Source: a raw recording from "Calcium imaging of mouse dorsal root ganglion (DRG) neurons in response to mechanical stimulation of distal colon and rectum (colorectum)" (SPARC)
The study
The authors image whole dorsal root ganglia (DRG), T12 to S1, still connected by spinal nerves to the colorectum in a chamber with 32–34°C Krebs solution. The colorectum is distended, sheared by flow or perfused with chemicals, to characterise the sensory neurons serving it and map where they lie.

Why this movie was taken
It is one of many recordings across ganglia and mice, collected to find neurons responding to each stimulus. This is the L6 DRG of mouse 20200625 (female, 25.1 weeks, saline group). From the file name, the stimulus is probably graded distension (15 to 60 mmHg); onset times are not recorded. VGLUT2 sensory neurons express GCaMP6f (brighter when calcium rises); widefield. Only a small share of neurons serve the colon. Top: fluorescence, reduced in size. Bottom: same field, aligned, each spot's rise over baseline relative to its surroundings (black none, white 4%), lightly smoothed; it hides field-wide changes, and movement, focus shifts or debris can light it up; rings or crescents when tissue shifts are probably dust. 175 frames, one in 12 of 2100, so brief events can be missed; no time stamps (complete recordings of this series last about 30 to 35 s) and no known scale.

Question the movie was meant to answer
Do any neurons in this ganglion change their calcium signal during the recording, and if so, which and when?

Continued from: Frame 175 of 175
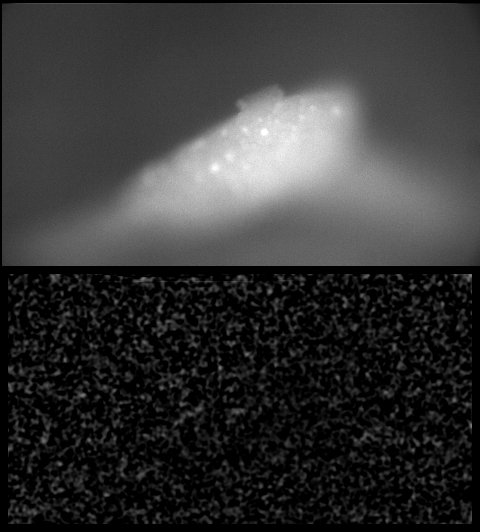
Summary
The L6 ganglion houses the cell bodies of sensory neurons, a few of which serve the colorectum. When the gut wall stretches, channels in their endings trigger spikes. Spikes invading the soma let in calcium, which GCaMP6f reports as a quick rise and slower decay.

Most neurons in view stayed quiet, but two fired repeatedly. Assuming 30–35 s in all, a small neuron just inside the upper margin, between the tag of tissue and the blunt-end soma, brightened at about 5–10 s (frames 25–50, two bursts) and again at frames 89–103, 111–114 and 117–122. These signals came from one place, so they are one cell. A neuron on the tag brightened at frames 28–43, 62–70 and 132–143. Peaks were about 1–5% above the surroundings, and most clearing took one to two seconds.

The ganglion also moved in a pattern: a weak shift from about frame 26, then three held shifts (63–83, 91–115, 124–148) with short returns between. Three other recordings of this ganglion show the same sequence, so the movement probably marks pressure steps tugging on the nerves. All light, background included, dimmed at frames 107–121, which is not a calcium change.

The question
Largely answered. Two neurons changed their calcium signal: the upper-margin cell (25–50, 89–103, 111–114, 117–122) and the tag cell (28–43, 62–70, 132–143). Both rose well beyond what comparable spots showed, and several bouts rose and fell while the tissue position was held. A small neuron above the brightest soma (26–67) probably responded more slowly. The mid-ganglion spot (81–88) is uncertain. The blunt-end signal (about 70–148) follows tissue position without delay and peaks during the dimming, so it is probably not firing.

The first responses began with the first shift, which fits low-threshold distension afferents. But neither cell fired in every held shift, and the pressure trace is missing, so thresholds cannot be assigned. Brief firing in the omitted frames cannot be excluded.

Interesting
1. The ganglion's movement may serve as a pressure clock. Its held shifts last about four to five seconds, close to the 5 s steps of 15, 30, 45 and 60 mmHg in an earlier study with this preparation (PMC6513768). The repetition is clear; the link to pressure is likely but inferred. Aligning a pressure trace with the movement would test it.

2. The upper-margin neuron fired in the first and third shifts and again as the third ended, but not in the second or fourth. Adaptation, contractions or spontaneous firing could explain this. In another recording, at a different focal depth, a signal at its position came at other times (about 53–79 and 163–173), which argues against a fixed response to pressure. Confidence is moderate. Repeated identical steps with an unstretched control would separate these.

3. The two brightest neurons never rose visibly above baseline. The very brightest is clipped in the displayed fluorescence, so its steadiness rests on the rise map alone. They may have more indicator, higher resting calcium or damage, or serve other targets. A lower exposure, a viability stain, a brief high-potassium challenge and tracer injected into the colon would distinguish these.

